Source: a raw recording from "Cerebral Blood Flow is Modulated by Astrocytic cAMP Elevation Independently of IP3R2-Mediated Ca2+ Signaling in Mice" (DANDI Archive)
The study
The authors ask whether a rise in astrocyte cAMP changes the diameter of brain blood vessels, and whether that needs calcium release through the IP3 receptor type 2 (IP3R2). They express bPAC, a bacterial enzyme that makes cAMP under blue light, in mouse cortical astrocytes by AAV.

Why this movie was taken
It is one of many recordings made to compare IP3R2 wild-type and knockout mice; it was not chosen for its content. This is a wild-type male, 18 weeks, awake. Somatosensory cortex is seen from above with a one-photon macroscope (560 nm excitation). Astrocytes carry Pink Flamindo, which brightens as cAMP rises; vessels are dark and single cells are not resolved. Left: fluorescence at fixed contrast. Right: smoothed change from the first 18 s (mid-grey none, white brighter, black dimmer, ±12%). Blue light is on from 18.9 to 19.9 s; the even flash then is light leaking into the camera. The excerpt runs 0 to 119.2 s in 150 frames, each averaging 4 raw frames taken at 5 per second. Motion and bleaching are uncorrected, and blood volume also alters brightness. Scale not recorded; the view may be rotated or mirrored.

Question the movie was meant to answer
Does the astrocyte cAMP signal change after a 1 s blue-light pulse in this wild-type mouse, and if so when, where and for how long?

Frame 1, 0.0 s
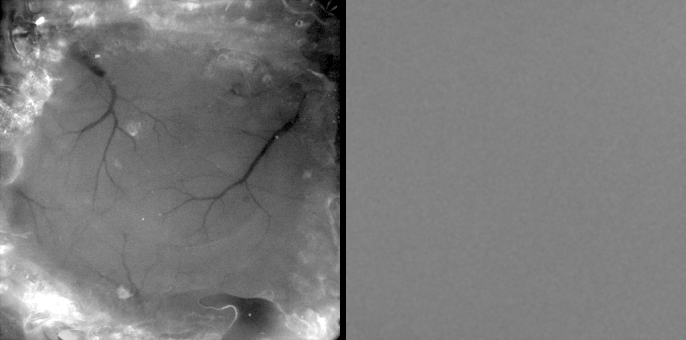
Cortical astrocytes tile this patch of somatosensory cortex, and their fine processes contact synapses while their endfeet wrap the vessels. In other work, noradrenaline and other Gs-coupled signals drive their adenylyl cyclases to make cAMP, phosphodiesterases break it down, and PKA is a main effector. Here bPAC bypasses the receptors: blue light should switch on its cyclase, which is known to stay active for seconds after the light ends, so cAMP could keep building beyond a 1 s pulse. Pink Flamindo, in the same astrocyte population, reports the balance of synthesis and breakdown, pooled over many cells and some depth. The experiment asks whether that balance shifts, and in the wider study whether vessels then change calibre with or without IP3R2.

The astrocytes are now at rest before stimulation. They give a fairly even glow across the exposed cortex, crossed by branching surface vessels that are dark because haemoglobin absorbs the 560 nm light; the very bright rim is probably tissue or cement at the window edge. The change map is flat, with no local cAMP rise, although this frame belongs to its own baseline. In an awake mouse, arousal and blood volume could still move the signal before the light.

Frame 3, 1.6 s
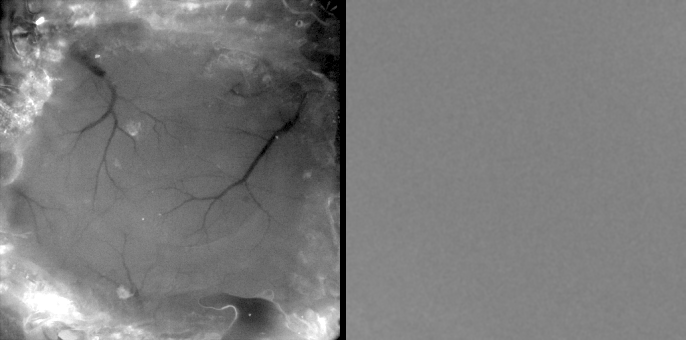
The astrocytes stay at rest over these 1.6 s: Pink Flamindo holds steady across the exposed cortex, and the change map stays flat, with no patch or vessel-following pattern rising above its fine grain. At the scale of pooled populations, cAMP synthesis and breakdown therefore appear balanced. That is probably a running equilibrium, with basal adenylyl cyclase activity matched by phosphodiesterases, rather than an absence of turnover; small or opposing changes in single cells would average out here.

The surface vessels keep the same branching pattern and show no obvious change in calibre, so there is no sign of a large blood-volume swing, such as a strong arousal response might bring. The flat signal also gives no hint that bPAC's dark activity, known to be low, is driving cAMP upward before the light, although a constant leak would be hidden in the baseline.

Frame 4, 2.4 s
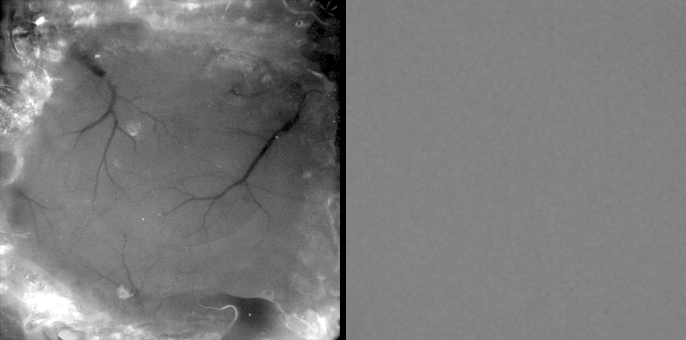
The astrocytes remain at their resting cAMP level: Pink Flamindo does not rise or fall beyond its fine grain anywhere in the exposed cortex, and the surface vessels keep their calibre at this resolution. Even the area that differs most between the two moments shows only reshuffled noise, with no patch that persists or spreads as a real cAMP signal would.

The imaging light is itself a useful control here. bPAC's flavin-binding BLUF domain is known to absorb blue light and very little at 560 nm, so continuous excitation of Pink Flamindo should leave the cyclase essentially off. The steady signal fits that expectation, although less than a second of extra baseline is a weak test and a slow drift could still emerge before the pulse.

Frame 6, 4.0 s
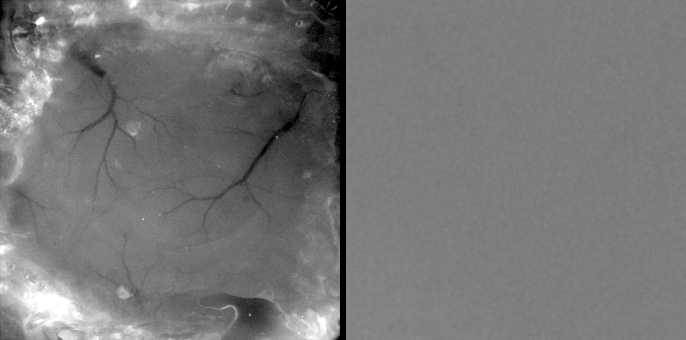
The astrocytes show no local cAMP event before the pulse. At most, the whole field dims very slightly and evenly, by well under one percent on the change map, with no patch or vessel-shaped border. A fall in cAMP in every astrocyte at once is possible, since noradrenergic axons reach wide areas of cortex and their tone varies in an awake animal. However, early bleaching of Pink Flamindo, or slightly more haemoglobin absorbing light in the capillary bed, would look the same and needs no change in cAMP.

The large surface vessels keep their calibre at this resolution, which argues against a big vascular swing but does not exclude a small capillary one. The resting signal may therefore carry a slow, shared drift, so a bPAC response should be judged by whether it departs from this drift after the blue light, in size, timing and spatial pattern.

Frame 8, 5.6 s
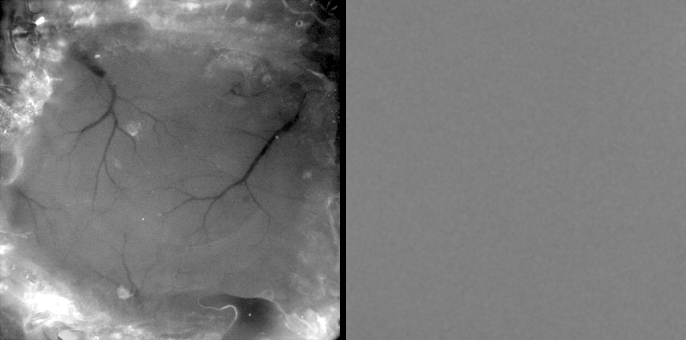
The astrocytes are still at their resting cAMP level. The faint, even dimming of the last note has reversed: the change map is back to about its baseline grey within 0.8 s and stays there, with no patch or vessel-shaped border and no visible change in surface-vessel calibre. My earlier suggestion of a slow, shared drift now looks wrong, because bleaching of Pink Flamindo would not recover so quickly and uniformly.

A real dip in cAMP is also unlikely. Clearing cAMP through phosphodiesterases and rebuilding it across a whole astrocyte population generally takes seconds or longer in other work, and would hardly be so uniform. Small fluctuations in excitation light, or in blood content of the capillary bed, are more probable. This flicker, well under one percent, is therefore a rough noise floor that any bPAC response must exceed and outlast.

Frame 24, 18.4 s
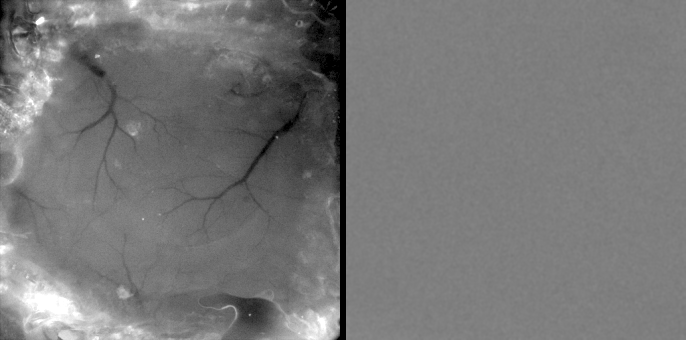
The astrocytes reach the blue-light pulse still at rest. Over nearly 13 s Pink Flamindo shows no lasting patch, wave or rise, and the change map ends no more than a shade dimmer than before, within its earlier flicker. This window is part of its own baseline, which hides a constant offset but would still reveal a strong ramp, so neither steady bPAC leak under 560 nm light nor fast bleaching is pushing the signal far.

The surface vessels keep their branching and calibre at this resolution. At about 16.0 s the map shows a very faint, brighter trace along the vessels, gone 0.8 s later. Its vessel shape and brevity suggest slight brain movement or a small change in blood absorption, rather than cAMP in endfeet, which would probably clear more slowly. A bPAC response should instead fill tissue between vessels and outlast the light leak.

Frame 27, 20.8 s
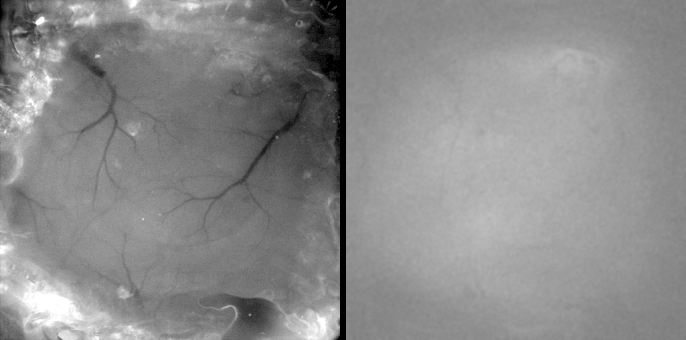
The astrocytes have had their blue pulse and have probably begun to make cAMP, although this is not yet secure. The flood of brightness at 19.2 s is light leak. Pink Flamindo then stays well above baseline, and the excess roughly halves between 20.0 and 20.8 s. That drop is nearly the same everywhere, about 3-5% even at the rim, and has the even pattern of the flash, so it is mostly the last of the leak rather than cAMP being cleared or the sensor relaxing.

What remains at 20.8 s is graded like tissue: about 4.5% centrally, 2.5% toward the right and 1% at the rim. bPAC raises cAMP quickly and keeps working for seconds after light, so an early rise is plausible. Photoswitching is the main rival, because Pink Flamindo is built on mApple (PMC5544736). In other mApple sensors that artefact fades over hundreds of milliseconds (PMC11095934), and Pink Flamindo without bPAC brightened little under blue light in cultured cells (PMC5544736). The pattern alone cannot separate the two, since both follow sensor expression and light dose. Faint dark lines mark the vessels, as expected where blood carries no sensor. A genuine cAMP response should persist or climb.

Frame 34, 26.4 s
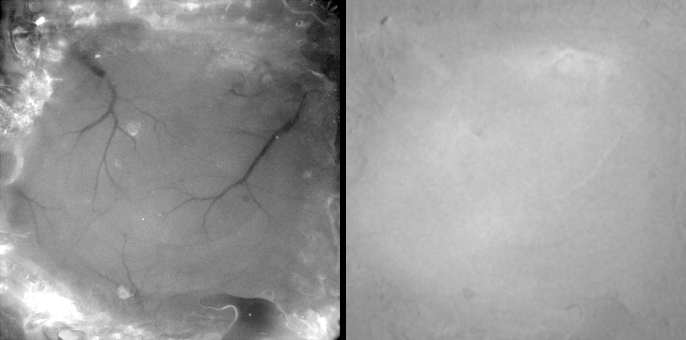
The astrocytes now appear to be building up cAMP. Pink Flamindo climbs from about 4.5% to just over 6% above baseline in the central cortex, and from about 4% to nearly 6% across the window. Most of this gain comes by 24.8 s, with little more by 26.4 s. Light leak has ended, and photoswitching of an mApple-based sensor should decay rather than grow. A continuing rise fits bPAC's lingering activity, which falls with a time constant of about 10 s after a flash in other work (PMC8522238), with synthesis outpacing phosphodiesterases.

The tissue brightens in the pattern already present at 20.8 s, most in the central and left-hand cortex and in a small patch near the upper window edge, with no travelling front. This suggests that many astrocytes respond in parallel, graded by light dose or expression. The margins also lighten, so scattered fluorescence or falling blood volume may contribute.

The vessels change too. Their faint dark lines fade at 24.0 s, and bright lines appear along the right-hand vessel and upper left-hand trunk by 26.4 s. The first step precedes the small image shift of 25.6-26.4 s, so less absorbing blood, perhaps from slight narrowing, may contribute; movement may add to it.

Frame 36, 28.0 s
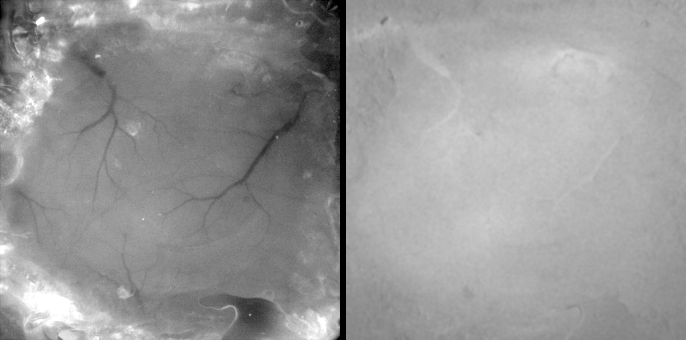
The astrocytes are holding the cAMP rise rather than extending it: Pink Flamindo stays about 6% above baseline across the central cortex, with no gain over these 1.6 s and perhaps a slight dimming by 28.0 s that is within flicker. Phosphodiesterases may now be roughly matching bPAC's waning synthesis, but sensor saturation could look the same, and the interval is too short to call a peak.

The vessels now show more change than the tissue. A bright trace spreads down the left-hand vessel and its branches, and the one on the right-hand vessel fades at 27.2 s, then returns stronger. The lines fill both trees with no dark partner edge, whereas a sideways shift of the brain would give paired bright and dark edges. A loss of absorbing blood, perhaps by narrowing, is therefore plausible, although a change of focus could also do this, since the rim does shift, and arousal could be the cause. No narrowing is evident in the fluorescence itself. Because the tissue did not brighten alongside, falling blood volume probably does not explain most of the broad signal.

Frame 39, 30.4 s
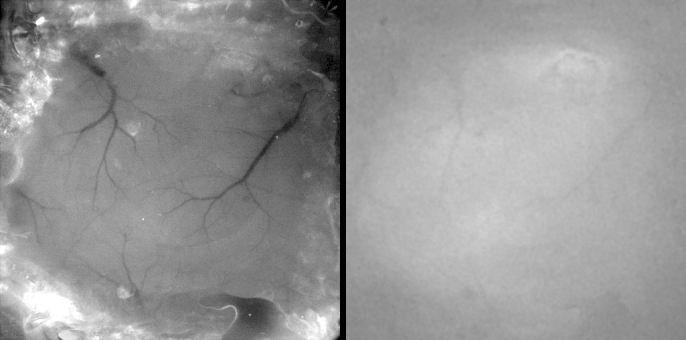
The astrocytes hold their cAMP rise: Pink Flamindo stays roughly 6% above baseline across the central cortex and somewhat lower toward the margins, more than ten seconds after the blue pulse. Such persistence further weakens photoswitching as the main cause and suggests that synthesis and breakdown are nearly balanced, although sensor saturation is still possible.

The vessels change faster. The bright trace along the left-hand vessel fades by 28.8 s and is gone by 29.6 s, when a faint dark line appears along its descending branch; by 30.4 s this line is clearer and reaches the trunk, with another along the right-hand vessel. Similar faint dark lines were present at 20.8-23.2 s, so the vessels are mainly returning to that state as the bright episode ends.

A dark line need not mean dilation. Blood carries no Pink Flamindo, so light from over a vessel should rise by a smaller fraction than light from the astrocytes around it. Slight dilation, driven by arousal or perhaps by astrocyte cAMP, could deepen the line, but the fluorescence shows no clear widening by 30.4 s.

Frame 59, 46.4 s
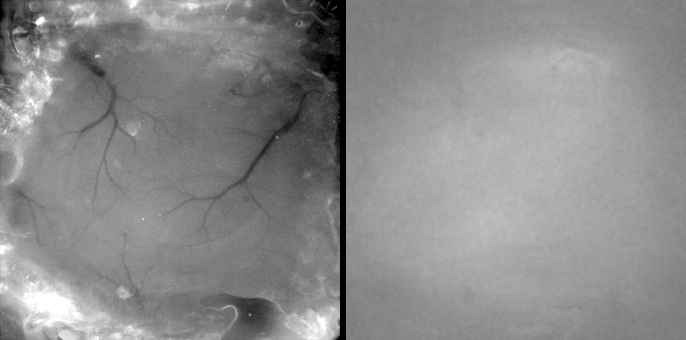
The astrocytes are now clearing cAMP faster than they make it. Pink Flamindo stays near its plateau, about 6-6.5% above baseline centrally, until about 36 s, then slips to just under 5%, with the whole window falling to about 4%. The left-hand and upper margins have come closest to rest. The decline is broad and gradual, as expected if bPAC's cyclase has largely shut off in the dark and phosphodiesterases are degrading what remains; uncorrected bleaching may add a little. The response has therefore outlasted the 1 s pulse by more than 26 s, and its highest level was a broad plateau rather than a sharp peak.

Both vessel trees stay darker than the surrounding tissue, most clearly the left-hand trunk and branches at about 37-44 s, with a weak moment at 45.6-46.4 s. Much of this is expected where blood carries no sensor. Yet the line deepens somewhat while the tissue signal falls, and the left-hand trunk looks about 4% wider at 37-44 s, close to the limit of measurement. Slight dilation or spontaneous vasomotion may therefore add to it. The tissue does not recover as this trace weakens, so blood in these surface vessels probably does not cause the dimming.

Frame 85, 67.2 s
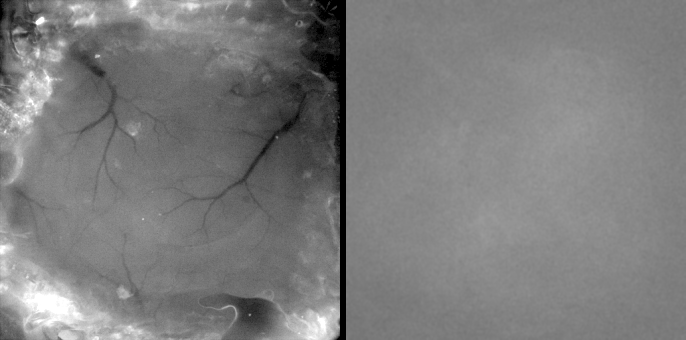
The astrocytes have cleared most of the bPAC-driven cAMP. Pink Flamindo has fallen from just under 5% to about 1.5% above baseline in the central cortex, and from about 4% to 1% across the window, with the margins at about baseline. Much of the fall had happened by 61.6 s, and the decline then continues gradually through small flickers, as expected if phosphodiesterases are draining a pool that bPAC no longer refills. The response has therefore lasted at least 40 s after a 1 s pulse, with a slow, tens-of-seconds return.

The remaining signal lies mainly in the central tissue and toward the right, while the left-hand cortex has lost a larger share of its rise. These astrocytes may clear cAMP more slowly, or they may have made more. Uncorrected bleaching could exaggerate the recovery, so cAMP may still be slightly above rest.

The left-hand vessel returns as a dark trace from 47.2 s, clear until about 53 s, and then fades along with the right-hand one, flickering as the tissue signal falls. That parallel fading fits blood lacking the sensor, perhaps with a little vasomotion; no clear calibre change outlasts the cAMP signal at this resolution.

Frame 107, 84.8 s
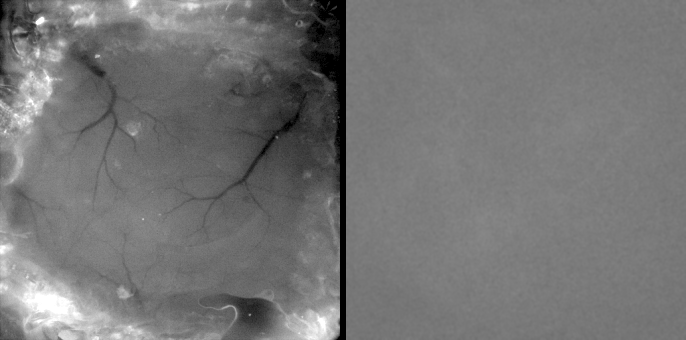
The astrocytes have returned to about their resting cAMP level. Pink Flamindo loses the last 1% or so of its rise in the central and right-hand cortex by 79.2 s, then stays level to 84.8 s, apart from small flicker. Synthesis and breakdown therefore appear balanced again, with bPAC probably off in the dark and phosphodiesterases having removed the extra cAMP. The population response lasted roughly 50-60 s after the 1 s pulse, rising over seconds and clearing over tens of seconds.

The endpoint is less certain than the shape. Most tissue now sits at or a shade below baseline, with barely lighter areas in the central and right-hand cortex. Slow bleaching could hide a small cAMP remnant there, while an undershoot below rest is not needed to explain the dimness.

The surface vessels show no lasting trace or calibre change at this resolution, so nothing suggests a vascular effect that persists after cAMP has cleared.

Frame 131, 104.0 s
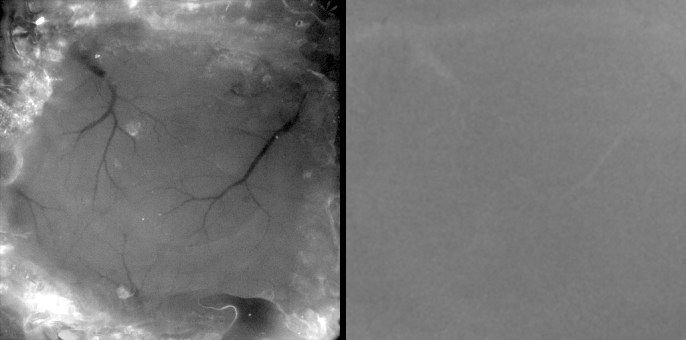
The astrocytes stay near resting cAMP while two brief disturbances pass through the vessels. Most of the cortex remains at or slightly below baseline, dipping by about 1% around 99.2 s and recovering within a second or two. That is too fast for bleaching alone and, so uniform, is more likely a change in blood content or illumination than in cAMP.

Both vessel trees brighten at 94.4-95.2 s and fade within about a second, with no detectable image shift. They brighten again from 100.0 s, stay clear and stronger from 100.8 to 103.2 s, and have partly faded by 104.0 s. This time rim features shift as well, but the shift has mostly settled at 103.2 s while the trace persists. The lines fill the vessels without dark partner edges, so movement alone is an unlikely source. The central tissue shows no matching sustained rise, which argues against cAMP made in endfeet. Less absorbing blood, perhaps from slight constriction during arousal, is more plausible; the left-hand trunk looks about 3% narrower, near the limit of measurement.

This resembles the bright traces at 26-28 s, yet comes some 75-80 s after the pulse with cAMP near rest. Those earlier traces therefore need not have been driven by bPAC.

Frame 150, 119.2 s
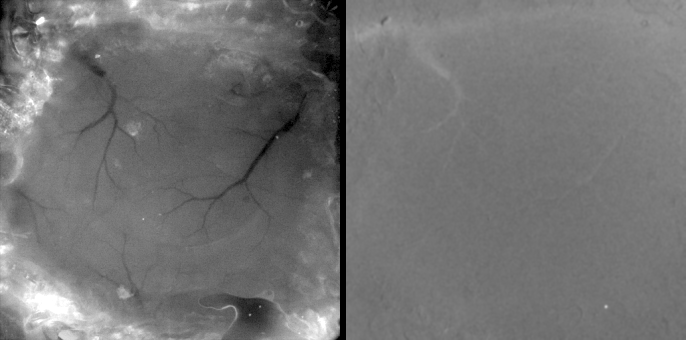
The astrocytes end the excerpt near resting cAMP, while the vessels go through another brief episode that appears unrelated to it. The tissue between vessels stays at or a shade below baseline apart from small flicker, so the bPAC response shows no second rise for some 40 s after it cleared.

The left-hand vessel darkens faintly at 111.2-112.0 s, showing that small dark traces can occur without raised cAMP, and the trees are almost blank by 114.4-116.0 s. Rim features then shift at 116.8 s, and a bright trace grows down the left-hand trunk into its branches, with a weaker one on the right-hand vessel by 117.6-118.4 s. This probably begins with the awake mouse moving. Yet the trace is strongest at 118.4 s, when the rim shift has eased, so movement alone may not explain it; less absorbing blood, perhaps from arousal-linked constriction, could add to it. Any narrowing is at the limit of what can be resolved.

Overall, a 1 s pulse probably produced one broad cAMP rise, strongest centrally, with a plateau from about 25 to 36 s and return by about 80 s. Without a recording lacking bPAC, sensor photoswitching and blood volume cannot be fully excluded.

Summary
Cortical astrocytes set their cAMP by balancing cyclase synthesis against phosphodiesterase breakdown, and Pink Flamindo reports the pooled result. At rest (0-18.4 s) the signal stayed within flicker below about one percent. After the blue pulse (18.9-19.9 s), an even light leak was gone by about 20.8 s, leaving a tissue-shaped signal of about 4.5% centrally that climbed to just over 6% by about 25 s. It held a broad plateau, about 6-6.5% centrally, until about 36 s. This fits bPAC's lingering activity, which decays over about 10 s in other work (PMC8522238). The central signal then fell to just under 5% by 46.4 s, about 1.5% by 67.2 s and near baseline by 75-80 s, as expected if phosphodiesterases drained a pool no longer refilled. Surface vessels stayed slightly darker than tissue for most of the response, and showed brief bright traces at 24-28, 95, 100-104 and 117-119 s, with at most a few percent change in apparent calibre. The tissue ended slightly below baseline, perhaps through bleaching.

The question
Yes, probably: astrocyte cAMP rose once after the 1 s pulse. The rise was probably under way by 20.8 s, is credible once the signal keeps climbing from 21.6 s, was highest at about 25-36 s and lasted some 55-60 s after the light. It was broad, strongest centrally and toward the left, weaker at the margins, with no travelling front. The 5.6, 26.4 and 67.2 s frames and the kymograph show rest, rise and decline.

The movie answers this partly: timing and extent are fairly clear, but the first second is masked by light leak, and bleaching blurs the endpoint. Without a bPAC-free control, photoswitching and blood volume remain possible contributors. Photoswitching is unlikely to explain most of the signal, because in another mApple sensor it decays within hundreds of milliseconds (PMC11095934). One wild-type recording cannot address IP3R2.

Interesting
1. The signal stayed near its highest level for more than fifteen seconds after the light and cleared over tens of seconds. Lingering bPAC activity may set the rise and plateau and phosphodiesterases the fall, though sensor kinetics could contribute. Confidence is moderate. Phosphodiesterase inhibition should prolong the fall; bPAC-free mice would isolate photoswitching.

2. Central cortex kept its signal longer than left-hand cortex: allowing for a simple linear drift, it fell to half about 39 s after the light, against about 32 s on the left and 34-35 s on the right. Another recording of this mouse shows the same order. Astrocyte regions may differ in cAMP clearance or amount made, but a fixed pattern of illumination or sensor response could mimic this. Confidence is moderate for the pattern and low for the cause. Graded pulses, with expression maps and a haemoglobin-insensitive reference, would test it.

3. The dark vessel lines appeared with the tissue signal and faded with it, so much of them probably reflects blood lacking the sensor; slight dilation may add to them. The bright traces recurred with cAMP near rest, once without any detectable image shift, so brief loss of absorbing blood, perhaps with arousal, is likelier than movement alone. Confidence in a cAMP link is low. Diameter measurements in a separate vessel label with locomotion and pupil tracking, plus sham pulses, would separate these.

